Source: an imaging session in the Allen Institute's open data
# Cells that stay on for a minute: a probably inhibitory network in superficial motor cortex

A neuron in this patch of mouse motor cortex normally forgets a flash of stimulating light within a few seconds. Four cells sometimes did not. After two or three flashes in quick succession, their calcium stepped up and stayed up for 40 to 60 seconds, while the cells around them carried on as before.

That resembles a firing mode known from certain inhibitory interneurons, and the rest of the population is consistent with that picture. Driving one cell often made a few particular others quieter. Most cells surged together at rest, and most joined in when the mouse licked. The session was designed to study how an animal learns to control a single neuron, but it says more about these cells than about learning.

## The cells and the experiment

The cells lay 120 micrometres below the surface of primary motor cortex, near the border of layers 1 and 2, in an awake, head-fixed, five-month-old female mouse. Her Ai230 transgene supplies both a calcium indicator, XCaMP-G, and a light-gated channel, ChRmine, so the same cell can be watched and made to fire. The records do not say which cell class expressed it, or how many days she had trained. Every statement here about cell type is an inference from what the cells did.

The experimenter picked 100 cells. One, the conditioned neuron, controlled a water spout for 23 minutes. After a tone, its fluorescence drove the spout towards the mouth, and the mouse had ten seconds to bring it in. A lick then released water. The spout's command signal followed this cell frame by frame, which ties the neural and behavioural clocks together. Three minutes of rest were recorded beforehand.

Before and after the task, a laser probed 60 of the cells in random order, with one brief flash every 1.1 seconds and 1,200 flashes per block. The conditioned neuron was not among them. The times of the flashes had to be read from the cells' responses, but the order of targets, the same in both blocks, could be recovered exactly. A flash usually drove just one recorded cell, though unrecorded neighbours may also have caught the light. Fifty-three targets answered strongly enough to study.

Percentage changes below are in fluorescence, relative to a cell's baseline or usual level. They are an indirect measure of firing.

## A few cells latch on after repeated flashes

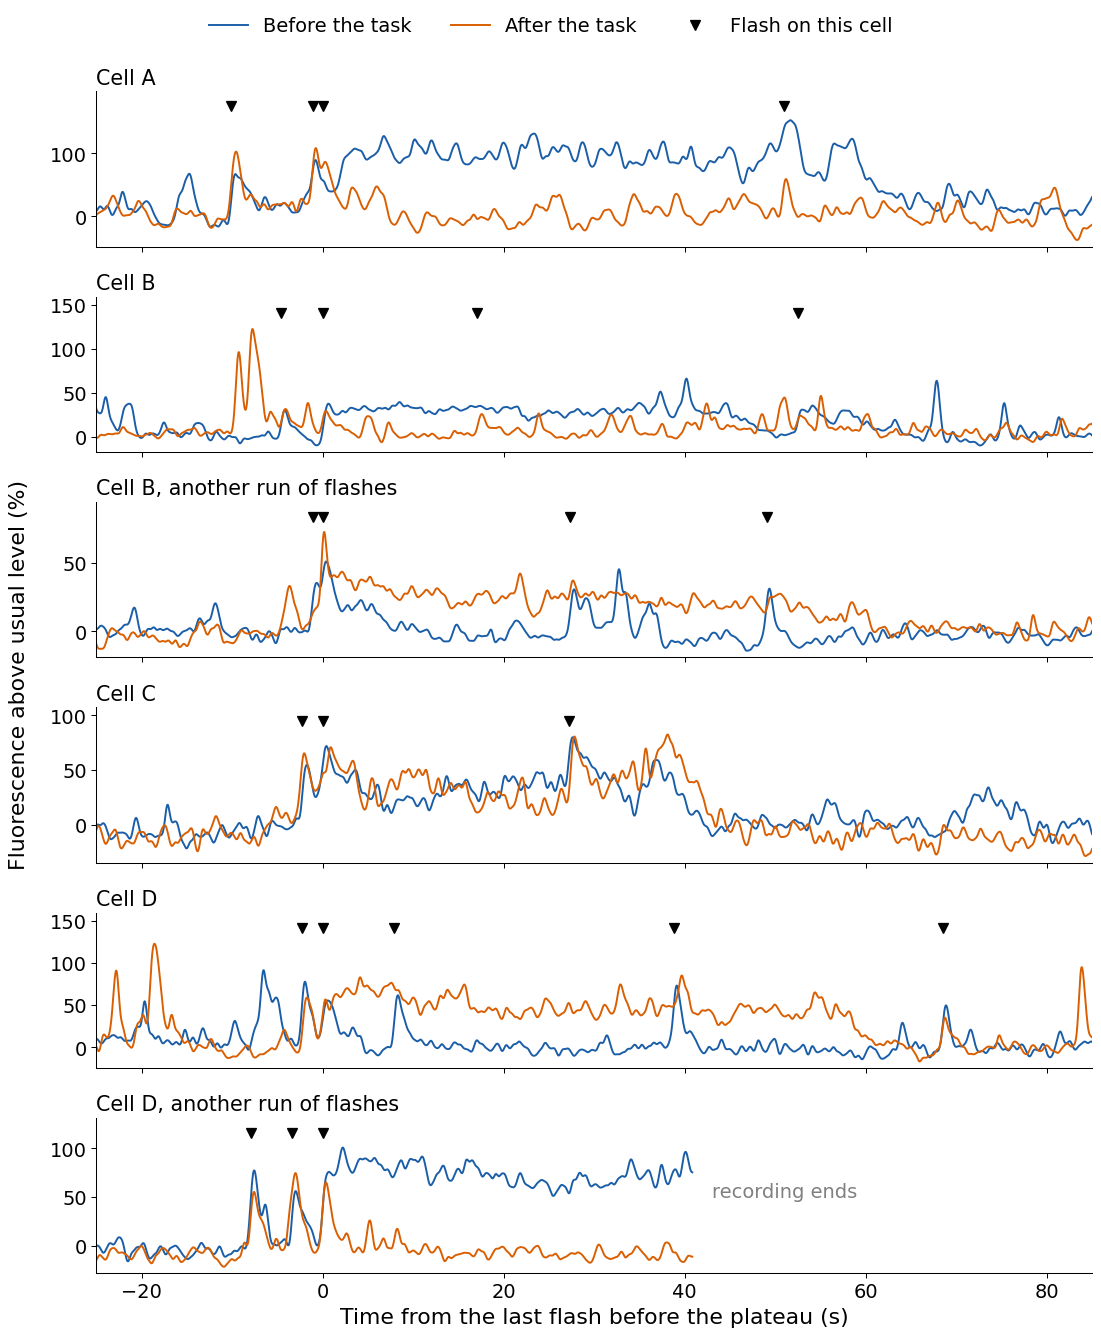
An ordinary flash raised its target by about 80%. The response peaked after a third of a second and fell by half in a further 0.8 seconds. It left little memory: a second flash three to five seconds later gave a response of normal size.

Seven episodes in four cells broke this rule. Each was a plateau 25 to 93% above the cell's usual level, lasting 42 to 63 seconds; the shortest was cut off by the end of the recording. No other cell held a steady raised level of its own for much more than 30 seconds, and no such plateau occurred at rest or during the task.

All seven, shown above, followed a run of flashes that happened to hit the same cell less than ten seconds apart. Across all responsive cells, 7 of 236 such runs ended in a plateau, against none of 1,580 isolated flashes. Within the four susceptible cells the counts were 7 of 24 and none of 128. Every successful run included two flashes less than five seconds apart. The other 49 cells never latched, although only 34 of them ever received a pair that close.

The outcome was close to all or none. In five cases, an identical run gave a plateau in one block and a response that faded within seconds in the other. Cell C latched after the same pair of flashes in both blocks, more than an hour apart, though its plateaus were the least steady and a later flash may have prolonged them. Cell A had already begun to recover when it climbed to its plateau, about two seconds after the last flash.

Once, cells B and D were on together for about a minute. Each had just received its own pair of flashes, so there is no sign that the state spreads from cell to cell.

Four plateaus began during brief surges of the whole population. But movement or arousal is unlikely to have held them up, because over each plateau the population averaged within about 6% of its usual level. Lasting injury is also unlikely: after a plateau ended, the cell answered flashes normally.

The closest known phenomenon is barrage firing. Some interneurons sum their own spikes over many seconds and then begin firing persistently from the far reaches of the axon (Sheffield and colleagues, 2011). In anaesthetised mice, about 60% of neurogliaform interneurons in the upper cortex can be pushed into this state, for 36 seconds on average (Suzuki and colleagues, 2014). In the hippocampus, astrocytes appear to do part of the summing (Deemyad and colleagues, 2018).

My guess is that these plateaus are barrage firing in an awake animal. Two things count against it. Published barrages take hundreds of spikes to start, probably more than two or three flashes supply, so natural firing would have to provide the rest. And the cells that a latched neuron usually suppressed were not consistently quieter during its plateau. Calcium alone cannot distinguish sustained spiking from a sustained, reversible calcium leak caused by the light.

## One cell's firing quiets selected others

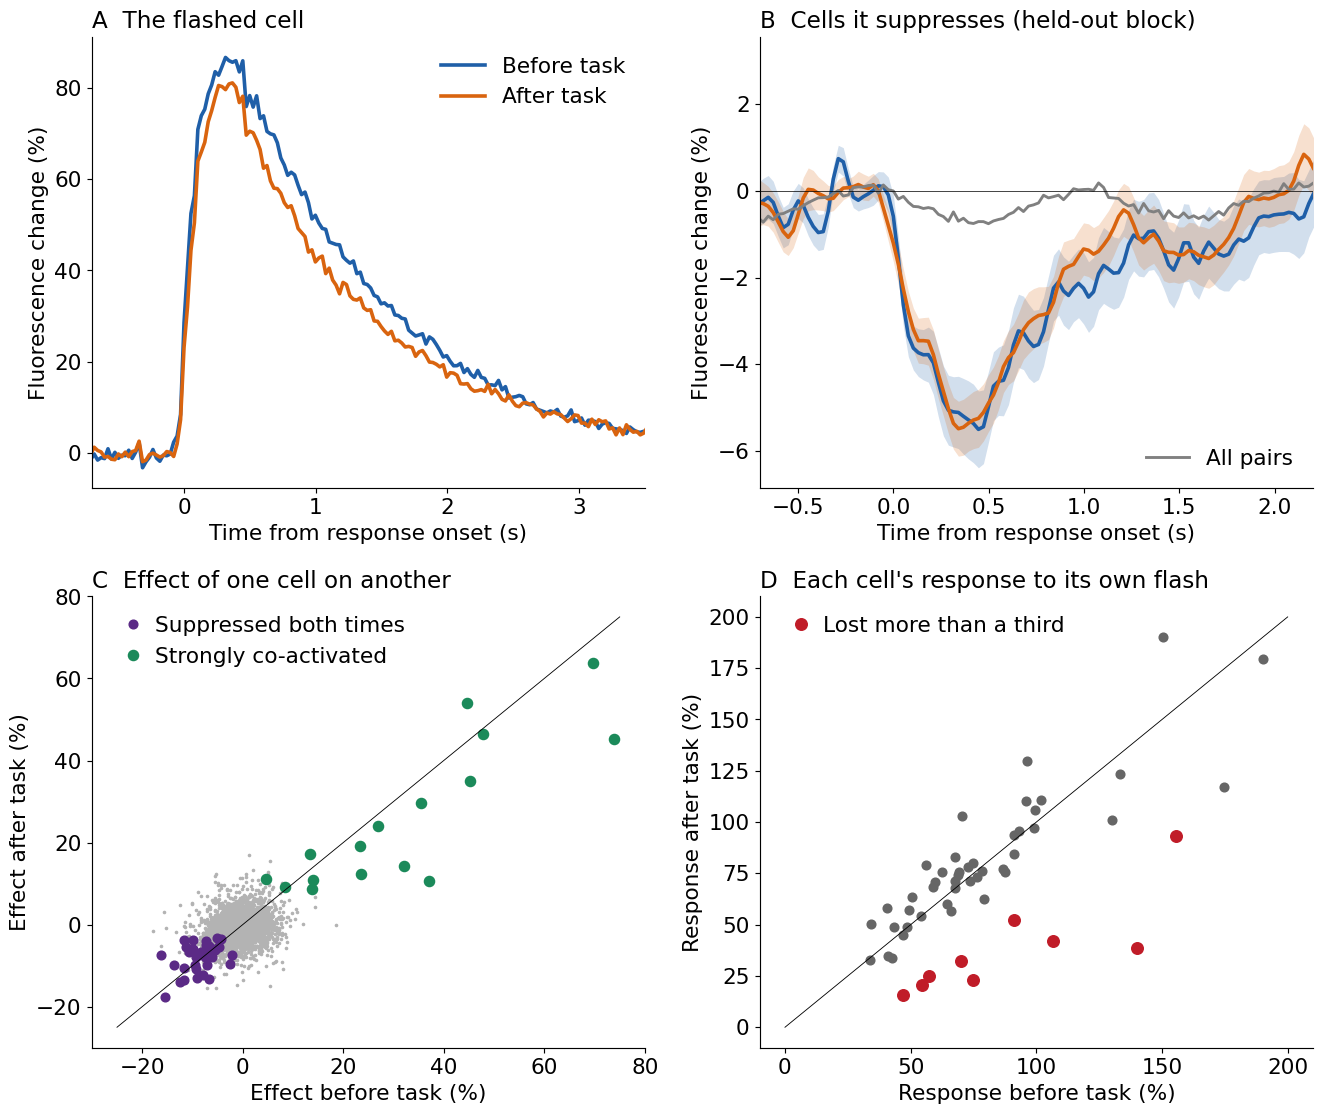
When one cell fired (panel A), the average other cell dimmed by 0.6%, in both blocks. That small average conceals a few much stronger links. Of 3,111 ordered pairs, 38 showed suppression both before and after the task, where two or three would be expected by chance. These links came from 19 different cells. Only nine pairs showed comparably repeatable weak excitation.

The suppression held up on fresh trials. Of 69 pairs picked for suppression in the first block, 63 were negative again in the second, by 4.5% on average across all 69. Picking in the second block and testing in the first gave 43 of 54, and 4.7%. Pairs picked for weak excitation went up or down about equally often when retested.

The dip began as the flashed cell rose, was deepest at 0.4 seconds and had half recovered by 0.8 seconds (panel B). It seems to be local. Cell positions were not available, but cells that the experimenter picked one after another, and which probably lay close together, suppressed each other by 1.9%. Cells far apart in that order did so by 0.3%.

The simplest mechanism is that many of the flashed cells release GABA onto other labelled cells that are firing continuously. A calcium signal can only fall if something was holding it up. This is not proof of identity, because single excitatory neurons in visual cortex also suppress their neighbours on balance, presumably through interneurons (Chettih and Harvey, 2019). But prompt, pair-specific suppression, together with the plateaus, makes an inhibitory population the better reading.

## Ten pairs fire together, perhaps because they share the light

Apart from those weak effects, ten pairs of cells showed strong co-activation, six of them in both directions (panel C, green). Flashing one member raised the other by a median of 30% before the task and 18% after. Before the task, that was about half of what the partner gave to its own flash. The two rose within a few tens of milliseconds of each other.

These were distinct cells, with independent imaging noise and often very unequal effects on one another. They were somewhat more alike at rest than other pairs, with a correlation of 0.64 against 0.46. Most had been picked in close succession, so they were probably neighbours.

Interneurons of the same type are often joined by electrical synapses, which could give fast, two-way excitation. But half of a full response is a great deal for such a junction to deliver, and ChRmine is very sensitive to light. Light spilling onto an adjacent cell is the likelier cause, and these pairs should not be counted as connections.

## The links outlasted the task, but nine cells became harder to drive

The 38 repeatable suppressive links averaged 8.3% before the task and 7.8% after, though choosing them for repeatability inflates both figures and favours a match. Across all the weak pairs, changes between blocks were no larger than trial-to-trial noise. Connectivity in motor cortex has been reported to change with learning of this task, in much larger samples (Daie and colleagues, 2026 preprint). With about 20 flashes per cell, modest changes would have been missed here.

What did change was how some cells answered the light itself (panel D). Nine of the 53 lost more than a third of their response, keeping a median of 39%. The other 44 kept a median of 103%, and a few of them gained more than a third. The loss was fully present early in the second block and did not recover over 23 minutes.

The nine had not faded or fallen silent. Their resting brightness was unchanged and their natural fluctuations were as large as before. They were somewhat livelier than the others, at rest as well as in the task, but no more engaged by drinking. They were also somewhat more correlated with the conditioned neuron, but that was one weak result among several comparisons. More clearly, they were nearly twice as bright as the rest, and seven had been picked almost consecutively.

That points to an optical or molecular cause. The beam may have been slightly off target in one part of the field, or the channel may have lost sensitivity in strongly expressing cells. Imaging light is known to desensitise a related channel, although ChRmine is expected to suffer less (Russell and colleagues, 2026). A real fall in excitability remains possible, but this session gives little reason to attribute it to learning.

## At rest, the population surges as one

Although some cells suppress one another, their natural activity mostly rose and fell together. In three minutes of rest the population surged ten times, each time for 1.5 to 6.5 seconds. Eighty-five of the 100 cells rose by more than 10% in these surges, and only two fell appreciably. The brain shifted by less than a micrometre on average.

The typical pair had a correlation of 0.36 at rest and 0.25 during the task. Which cells went with which was largely preserved: the two patterns of pairwise correlation matched at 0.74, and still at 0.67 with the population-wide signal set aside. The cells that surged most at rest also tended to respond most during drinking (rank correlation 0.62).

A shared input, much stronger than the inhibition between cells, would produce this. Fidgeting or arousal is the obvious candidate, though no pupil or body recording was available to check. Glow from surrounding axons and dendrites also inflates the correlations. It is unlikely to be the whole story, since the middle 90% of cells ranged from a 5% to a 66% rise in the same surges.

## Drinking recruits an early group and a late group

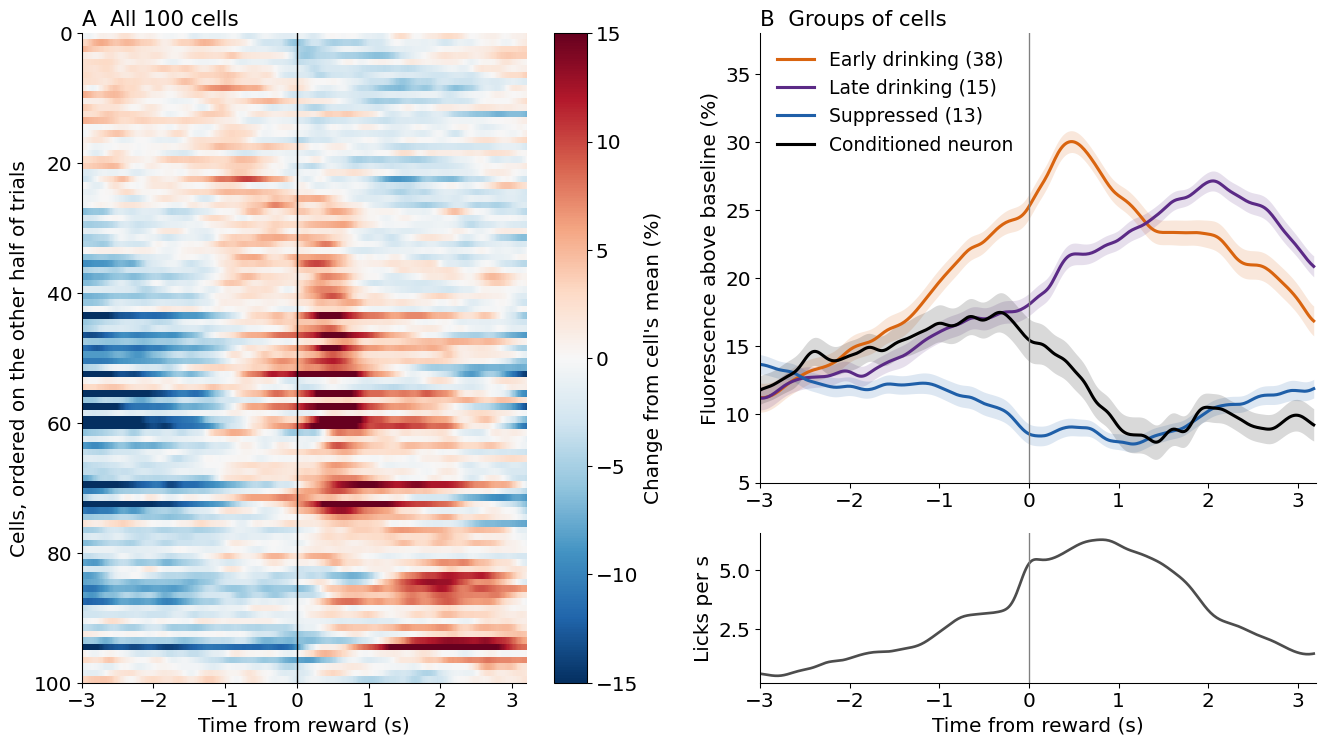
Sixty cells were more active during the two seconds after reward than early in the trial, by a median of 10% and at most 40%. Thirteen were less active. The tone that opened a trial raised only 11 cells, but it came less than a second after the spout withdrew, which itself excited 46 and could have masked a response.

The drinking cells came in two waves. Thirty-eight climbed as the spout approached and peaked about half a second after the water. Fifteen peaked at about 2.1 seconds, as licking wound down. The order of peaks repeated between alternate trials, with a rank correlation of 0.79 among the 70 cells with a reliable time course. The early peak stayed fixed whatever the length of the drink. The late peak moved from 2.0 to 2.5 seconds as licking bouts lengthened from 1.4 to 2.5 seconds, so it only partly followed the end of licking.

The early cells did not need water. On 93% of successful trials the mouse began licking before the spout arrived. In 57 bouts that started well before any reward, all 38 early cells rose, by 10% on average. Their response to drinking did not fade over 125 rewards.

The brain moved about 2.5 micrometres during drinking, so motion and behaviour are hard to separate fully. However, when drinking and waiting were compared at the same measured brain position, the rise was undiminished, at 11%. The dips are less secure, since only two or three remained once everything that varied with motion was discounted.

The early cells therefore seem to follow the act of licking, or the arousal that goes with it, more than the reward. If both groups are interneurons, inhibition near the cortical surface shifts from one set of cells to another within each drink. Flashing early cells had no special effect on the cells that dipped, so nothing here shows that one group holds the other down.

## The conditioned neuron succeeded without clearly learning

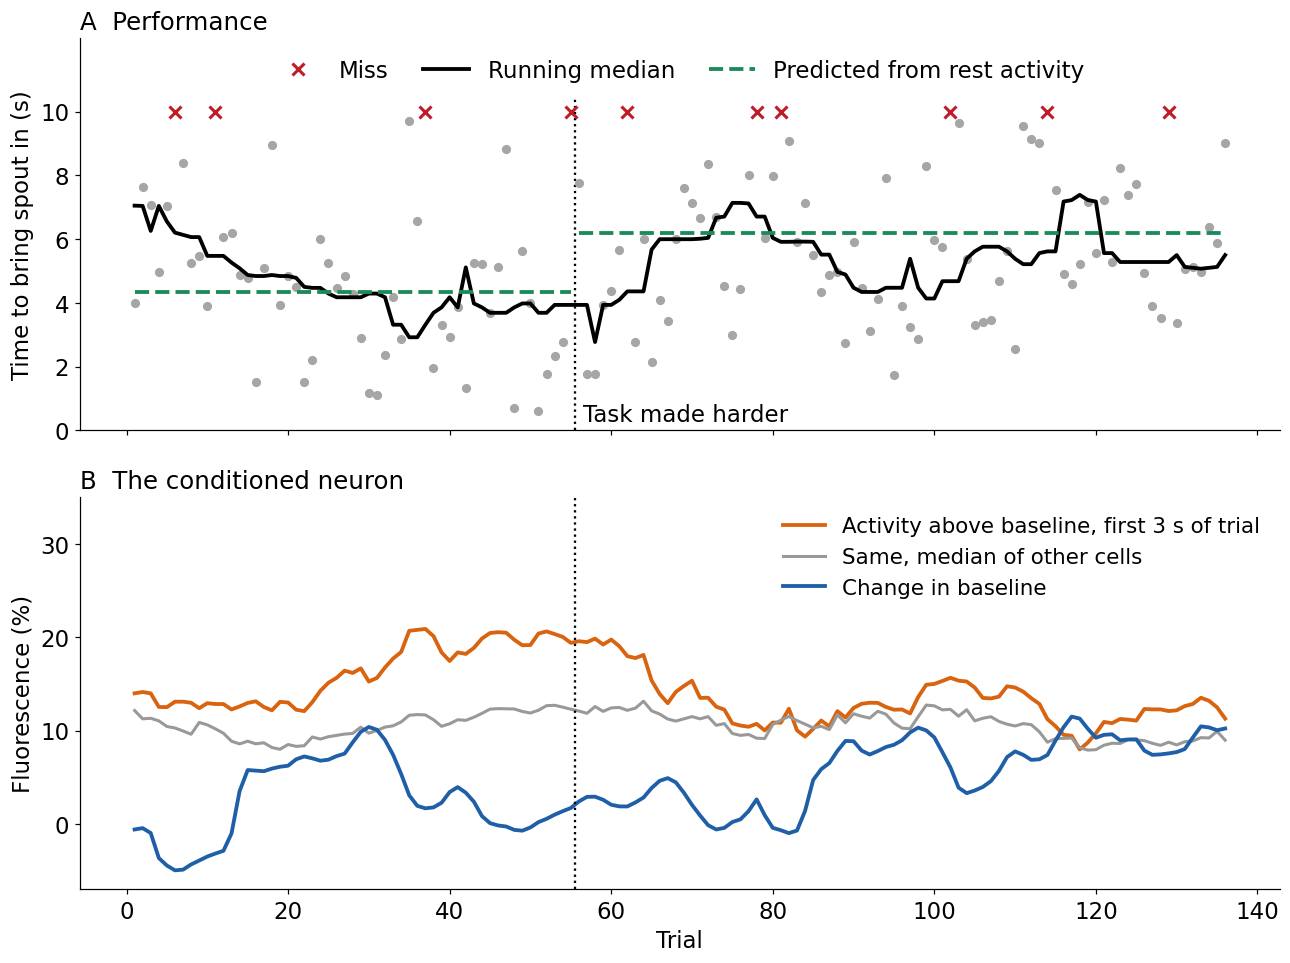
The conditioned neuron brought the spout in on 126 of 136 trials. It rose as the spout approached, as the task required, and fell to about half that activity during drinking, unlike most of the population. Even so, it was no independent agent. The other 99 cells predicted 43% of its fluctuations in held-out stretches of the task, although no single flashed cell measurably moved it.

The first nine minutes look like learning. The median time to bring in the spout fell from 5.4 seconds in the first 20 trials to 3.8 seconds in trials 36 to 55. The cell's activity in the first three seconds of a trial grew from 13% to 19% above baseline, although about ten other cells gained more. From trial 56, the same fluorescence moved the spout 30% more slowly. Trials then took a median of 5.6 seconds and did not improve.

The cell's resting activity, however, would have done about as well. Played through the same rule, it brings the spout in after 4.4 seconds under the easy setting, against 4.8 seconds in the real trials. Under the hard setting it takes 6.2 seconds and succeeds 85% of the time, against a real 5.6 seconds and 93%. The cell's mean brightness in the task was the same as at rest.

The small early gain lasted, but changed form. In the last 20 trials, early-trial activity was back down to 11%, while the cell's wandering baseline stood about 10% above its low starting level. Without that rise, only 8 of those trials would have succeeded instead of 19. The spout follows baseline and activity together. Their sum was 4% below the cell's resting average in the first 20 trials, and 3% above it both in trials 36 to 55 and in the last 20. The higher baseline could be steadier firing or optical drift, although the typical cell's baseline rose by only 1%.

Mice in this task typically raise the conditioned neuron's activity within tens of trials, more than that of its neighbours (Daie and colleagues). Here the gain was modest, and much of it was recovery from a slow start. One possible reason is that the cell already sat above the movement threshold most of the time, so water arrived with little pressure to change.

## What this session suggests

In one mouse, the labelled cells near the top of motor cortex rose together, probably under a common drive, and divided up the time course of drinking. About a third of those tested suppressed particular partners when flashed. A few could also turn seconds of strong activation into a minute of raised calcium. That they are interneurons, and that the latching cells are neurogliaform cells in barrage firing, are hypotheses. Recording voltage from these cells while deliberately pairing flashes a few seconds apart would test the second directly.

